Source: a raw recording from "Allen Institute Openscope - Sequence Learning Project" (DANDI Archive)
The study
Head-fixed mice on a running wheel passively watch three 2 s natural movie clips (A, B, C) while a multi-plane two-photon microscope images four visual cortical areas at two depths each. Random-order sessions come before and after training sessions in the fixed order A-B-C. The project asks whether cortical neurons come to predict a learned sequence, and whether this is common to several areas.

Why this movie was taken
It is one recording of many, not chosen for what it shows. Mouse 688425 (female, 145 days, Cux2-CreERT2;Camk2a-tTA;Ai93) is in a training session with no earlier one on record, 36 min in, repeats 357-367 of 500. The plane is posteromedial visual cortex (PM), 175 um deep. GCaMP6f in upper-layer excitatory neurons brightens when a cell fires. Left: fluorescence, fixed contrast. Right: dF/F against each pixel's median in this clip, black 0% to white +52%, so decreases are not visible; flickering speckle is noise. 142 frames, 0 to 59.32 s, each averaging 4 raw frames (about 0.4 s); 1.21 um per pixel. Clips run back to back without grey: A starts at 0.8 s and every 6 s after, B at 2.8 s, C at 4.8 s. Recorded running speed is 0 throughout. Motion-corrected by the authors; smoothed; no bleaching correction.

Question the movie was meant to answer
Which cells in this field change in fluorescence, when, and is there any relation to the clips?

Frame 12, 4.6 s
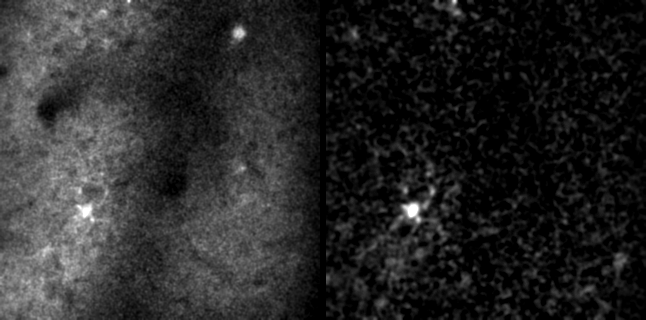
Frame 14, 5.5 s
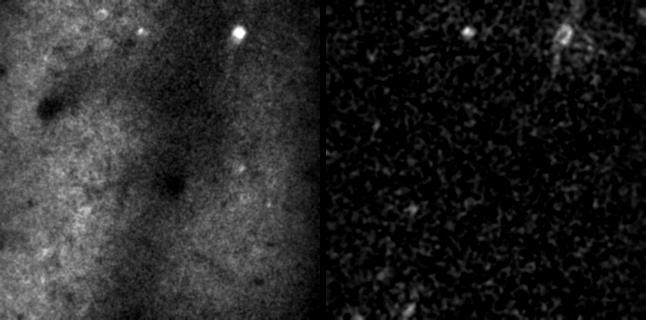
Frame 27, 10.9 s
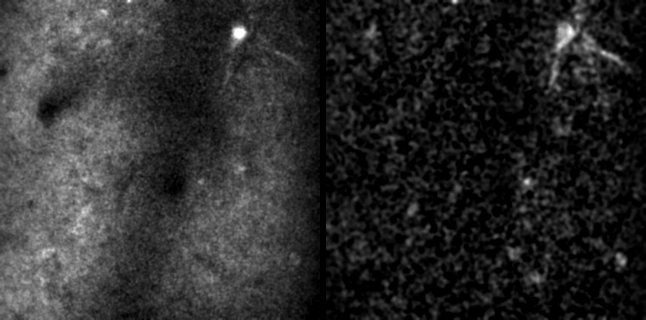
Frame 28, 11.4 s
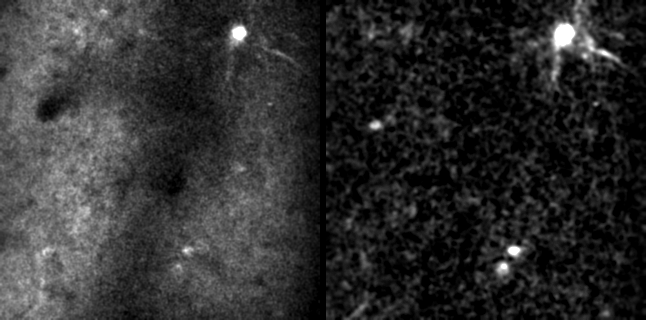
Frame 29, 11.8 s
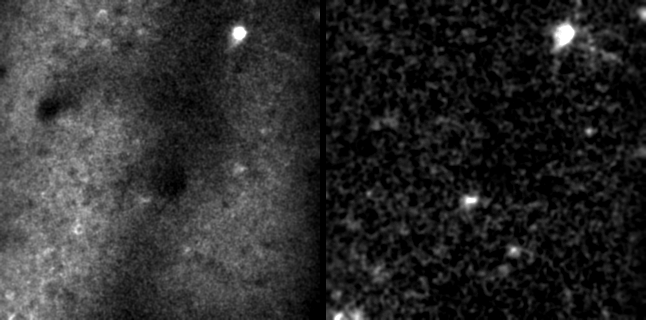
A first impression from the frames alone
The start of the C-linked burst seems to move later: often before C in the first half of the clip, at or after the switch in the second half. Seen in the raw signal (notes): the soma starts rising about 0.4-0.6 s before C at 4.2, 16.4, 22.3 and 28.2 s. Later onsets are seen at 34.9 s, at 46.7 s (slight), at 53.0 s and at 58.9 s, all within about 0.2 s of the switch, with most of the rise inside C. The 10.9 s burst, already near the switch, breaks a clean trend. Inference: a late-B or anticipatory component may be lost while the early-C drive survives, which would separate two inputs to one cell. Alternatives are detection threshold in weaker bursts, 0.4 s averaging, adaptation to late-B images, or chance with about nine bursts. The images do not change between repeats, so a real shift must come from the cell, gaze, arousal or network.

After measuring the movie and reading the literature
One neuron's burst wobbles without clear drift
A bright mouse visual-cortex neuron fires around the cut from clip B to clip C at times that vary from repeat to repeat without a demonstrated drift, and three days earlier, before sequence training, the same cell already fired at the end of B and early in C when the clips came in random order.

This concerns one neuron for one minute. The decisive test, its trace over all 500 repeats at full frame rate with eye and pupil data, cannot be run on this excerpt.

A bright upper-layer neuron in area PM bursts at 9 of 10 cuts from clip B to clip C; the cut at 40.8 s has none. The first reader saw onsets move later and proposed that a late-B drive fades while an early-C drive survives.

The soma's threshold onsets do look like that: -0.48 s on average in the first five bursts and +0.08 s in the last four, p 0.052. A centroid split gives +0.31 s, p 0.048, but the split was chosen after seeing the data. Without the first, shallow burst, rho is 0.51-0.71. Against a trend, the onset measure shows none in unsaturated soma pixels, ring or dendrites, and fitted event times over all nine bursts give rho 0.07-0.18, p 0.66-0.88. The early bursts are three neighbours, at 16.8, 22.8 and 28.8 s, with later bursts on both sides.

The scatter itself is real. Burst centroids vary by 0.21 s, against 0.07 s in two neighbouring cells and 0.035 s in simulated constant bursts on the same frame times. Frame averaging alone therefore does not produce it.

The same cell appears in a movie taken three days earlier, before training, with clips in random order. It fired at the end of 3 of 4 B clips, followed by B, A or grey, and early in 5 of 8 C clips, none after B; both survive a window-scanned shift test at p = 0.008, and grey gave 0 of 8. It also fired in 2 of 9 A clips and fell silent late in that movie. So images on either side of the cut drove this cell before it could have learned the order, which argues against learned anticipation as the origin of its end-of-B firing.

That does not explain the wobble. I expected a changing mix of the two responses, but two fixed parts fit about three times worse than one burst of variable time, chiefly at 16.8 and 46.8 s. Shared times chosen freely do not rescue two parts; three fit better with more parameters. Whether event time moves, or several drives vary, with gaze or arousal or otherwise, is untested.

The nearest work opened is Xia et al. (PMC8397750): V1 cells answer movies in fixed-time episodes whose gains vary across weeks. PMC10849505 reports pre-transition ramping before sequence training. What is left as new is one PM cell's 0.2 s timing scatter at a clip cut. No paper from this dataset was found.

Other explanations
1. Steady loss of a late-B drive while early-C drive survives. For: soma onset p 0.052, centroid split p 0.048, rho 0.51-0.71 without the first burst. Against: fitted event times p 0.66-0.88, no significant trend in either fitted weight or in their share (all p >= 0.07; that model fits poorly), dendrites show no trend. About 10%. Not tested: the 500-repeat trace at full frame rate.

2. Threshold or sampling artefact. For: the onset trend is confined to the slow, saturating soma and disappears in other compartments. Against: simulated sampling gives neither the scatter nor the soma trend, and neighbours are tight. As the whole story about 7%; as a contributor to the apparent trend, likely.

3. Learned anticipation of C. Against as the origin of end-of-B firing: present before training with other successors (3 of 4 B clips). For: the 16.8 s burst (fitted -0.24 s) precedes the naive end-of-B time; training could have advanced or enlarged the response. About 8%.

4. Motion, focus or whole-field change. Against: no whole-pixel shift, two neighbours keep time. Sub-pixel and depth shifts not tested. About 3%.

5. Gaze or arousal moving or gating the drives. Not testable here, and compatible with the best explanation.

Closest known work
PMC8397750 (Xia et al. 2021, passages opened), the nearest: V1 layer 2/3 neurons answer a natural movie with short episodes, stable in movie time and unstable in gain, and episodes of one neuron vary separately across weeks. Same: one cell with more than one clip-locked episode (seen here in the random-order session). Differs: V1, GCaMP6s, weeks, one movie; here one PM cell, seconds, adjoining clips. The timing wobble here is not what that paper stresses, which is stable timing. Left as new: only that one PM cell's burst at a clip cut scatters by about 0.2 s, a single case.

PMC10849505 (passages opened): layer 2/3 V1 under multi-day sequence training; more cells peak near transitions after training, but ramping before the next sequence exists at baseline, and timing patterns based on early trials do not differ significantly over the session. Same: pre-transition activity before training. Differs: V1, short sequence elements, population statistics.

Seen as search abstracts only, not opened: PMC8397766 (drift of movie responses across sessions), PMC9481246 (behavioural state and drift), PMC8169103 (human fMRI moves earlier with repeated viewing, the opposite direction).

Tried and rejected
My own first reading, a changing balance of two fixed responses: rejected as shown, because one free-time event fits with about a third of the error in soma, ring and dendrites. Frame sampling as the source of scatter: rejected by simulation. Burst size: larger bursts tend to be earlier, rho -0.17 to -0.52 with nine bursts, undecided. Neighbour or other-cell drift: none significant. The automatic detector scored only six bursts of the target (rho 0.60, p 0.21) owing to its slow decay and dendrite-filled surround, so its null set is indicative only. The V1 movie of this mouse shows another plane and cannot hold this cell. Not run because the data are not here: full-rate deconvolution over 500 repeats, pupil and eye position.

